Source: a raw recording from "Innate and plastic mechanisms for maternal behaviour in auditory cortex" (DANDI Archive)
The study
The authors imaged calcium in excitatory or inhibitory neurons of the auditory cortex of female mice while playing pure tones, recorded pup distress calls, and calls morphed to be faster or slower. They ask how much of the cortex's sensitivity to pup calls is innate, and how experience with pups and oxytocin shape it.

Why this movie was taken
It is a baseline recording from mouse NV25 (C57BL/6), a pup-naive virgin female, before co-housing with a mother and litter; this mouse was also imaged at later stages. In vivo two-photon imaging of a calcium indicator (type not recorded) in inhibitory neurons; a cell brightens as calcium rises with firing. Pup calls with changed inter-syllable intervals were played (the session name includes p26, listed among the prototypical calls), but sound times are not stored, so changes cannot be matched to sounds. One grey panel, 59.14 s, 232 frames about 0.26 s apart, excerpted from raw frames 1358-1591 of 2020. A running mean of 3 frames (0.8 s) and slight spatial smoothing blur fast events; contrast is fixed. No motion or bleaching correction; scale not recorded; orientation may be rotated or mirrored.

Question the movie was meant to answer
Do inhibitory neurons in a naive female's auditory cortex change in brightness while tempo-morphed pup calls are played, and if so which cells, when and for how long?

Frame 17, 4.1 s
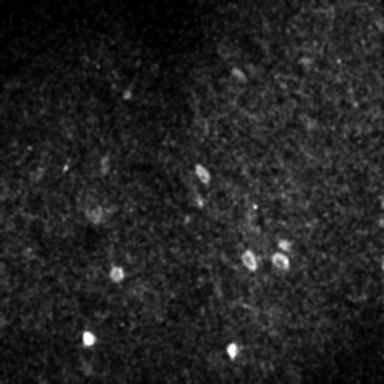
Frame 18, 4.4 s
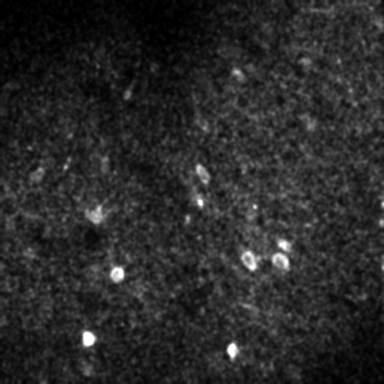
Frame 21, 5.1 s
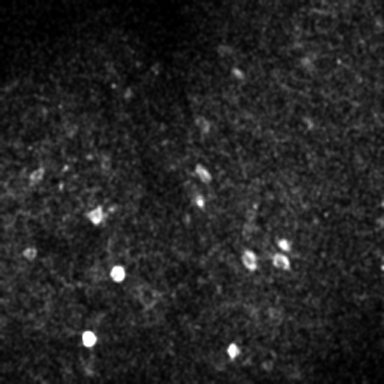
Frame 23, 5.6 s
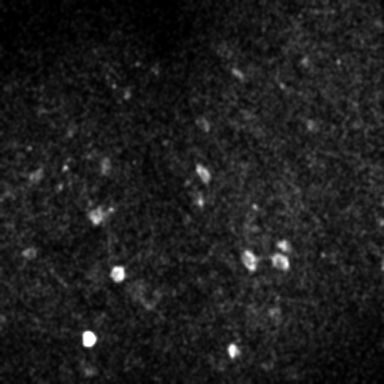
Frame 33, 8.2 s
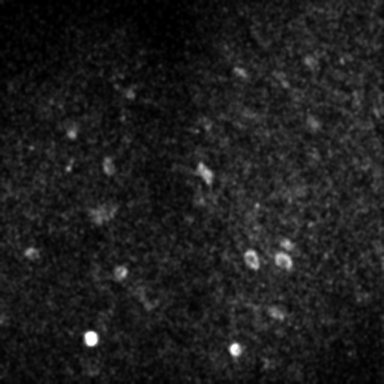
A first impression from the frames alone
One abrupt, strongly unequal population burst in an otherwise uncoordinated minute. Seen: between about 3.8 and 5.6 s many interneurons and the neuropil brighten together. The isolated cell goes from a dim ring to the display ceiling, the large cluster cells rise only slightly, and the rings keep their shape with no slip. Nothing as strong recurs in the minute. Known: interneuron classes differ in their drive by sound and by behavioural state. Inference: the graded recruitment could reflect subtype, sound tuning or a change in arousal. A rare burst during presumably repeated calls is not what a simple, reliable evoked response predicts, although sound times are missing.

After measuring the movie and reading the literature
One unusually strong, uneven burst of inhibitory cells
For about one second, half of 16 inhibitory-cell regions measured in one mouse's hearing cortex brightened more than at any other time, by very different amounts; this looks like real cell activity rather than movement or lighting, but its cause is unknown.

What cannot be tested comes first: sound, pupil and running times are not stored, there is no second channel, and only 59 s of a 2020-frame recording are here. The cause of this event is therefore unknown.

What is seen: from about 4 to 5.5 s, cells and neuropil brighten together, background reaching 1.67 times its median against 1.28 for the next peak. Of 16 regions, 8 rise more than in any comparison window, later in this clip or in the same field's other naive clip; 3 are intermediate and 5 are not distinguishable from ordinary fluctuation. Sizes differ greatly: about three times the median in the processes cell, small body and isolated cell, 0.16-0.35 in the large cluster cells, none in the elongated cell. The regions were chosen by eye on images that include the burst, so the 8 of 16 is biased towards responders.

Could the processing have made it? The 3-frame running mean blurs and weakens a brief event and hides its true onset; it cannot create one lasting several frames. The display ceiling clips the isolated cell, understating inequality. The excerpt may exaggerate rarity. Motion and focus are steady during the burst, and dark or non-responding regions rule out gain or light. A right-to-left sweep disappears once the slow scan axis is corrected.

The 'otherwise uncoordinated minute' is wrong: cells share weak correlation outside the burst (0.12 against a shuffle limit of 0.025), and smaller field-wide peaks occur.

On calls: another naive mouse brightens every 10.24 s, which shows that the folding test works. In this clip the test is negative, and injected field responses of 15% are found at all five phases, but 10% at only two of five. A reliable large field response on every trial is unlikely; a weak, adapting or tempo-specific one is not excluded.

On state: image movement follows the burst, but only at the 88th percentile of windows, and it follows other events inconsistently (3 of 10 at or above the 90th). This is weak support for arousal.

On repetition: no event this large in 5 other movies, smaller ones in 2. The same participants do not reliably return (1 of 6 rank comparisons, uncorrected).

Nearest known work, opened, is PMC6557841, with strongly coupled and uncoupled interneurons in visual cortex; PMC10216262 shows heterogeneous arousal coupling in auditory cortex. What is left is one instance of a known kind. The source paper could not be read.

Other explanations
1. Call-evoked but unreliable, adapting or tempo-specific response (about 0.3). For: an auditory field with calls playing. In 883 the field brightens every 40 raw frames (10.24 s, 64% of variance, 0 of 300 shuffles family-wise), and file lengths 820, 1220, 2020 fit 20+40n (inference). Against: main clip p=0.22 with the burst, p=0.66 without; 0 of 10 cells significant with the burst removed (lowest p=0.06); peak frames modulo 40 scatter (17, 3, 9, 21, 36, 30). Limits: a 10% field response was found at only 2 of 5 phases, 5% at 0 of 5, and about 6 trials cannot test one tempo among several.
2. Movement or depth change during the burst (about 0.03): a check speaks against it.
3. Illumination, gain or light leak (about 0.01): non-responding cells and the dark zone speak against it.
4. Neuropil bleed-through (about 0.03 for the main responders): they survive both coefficients, but dim cells may be partly contaminated.
5. Travelling wave: half-rise is 0.21 s earlier at the right, but band shifts show x is the slow scan axis. After correction the slope is -0.06 to +0.01 s per field: no wave.
6. Epileptiform or overexpression event (about 0.03): single and brief; not tested.

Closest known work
Nearest: PMC6557841 (opened). In V1, PV and VIP interneurons are highly synchronised and SST cells split into network-coupled and uncoupled groups. Same: coupled and uncoupled interneurons side by side. Different: V1, identified types, long spontaneous recordings with running; no single outsize event in the passages read.
PMC9279161 (opened): V1 inhibitory subtypes differ in state modulation along a transcriptomic axis. Different area, with behaviour.
PMC10216262 (opened): SOM and non-SOM cells in auditory cortex relate heterogeneously to arousal. Same cortex; pupil and running recorded.
PMC6968873 (opened): stable correlated spontaneous activity in mouse auditory cortex; not interneuron-selected.
PMC8387235 (opened): PVN and auditory cortex during co-housing; no interneuron bursts in the passages read.
PMC6338468 (abstract only): synchronous neuropil bouts of striatal cholinergic interneurons.
Left as new: only this instance, a single outsize, uneven event in naive auditory cortex, cell types unknown.

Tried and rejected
Propagating wave: scan artefact for the main burst; larger lags at 33-49 s are not resolved and mostly coincide with motion. Fixed participants: not supported. Burst-then-movement rule: not general. Movement-linked subset: the upper-left cell follows displacement (r=0.57), but focus change is not excluded, and the lower-right cell's correlation (0.26, p=0.25) is not significant. Trial locking: absent in main, present in 883. Periods near 30 frames in 776 (family-wise p=0.12) and 42.5 in 816 (p=0.03) are not relied on. Whole-field brightness against displacement: r=0.13.

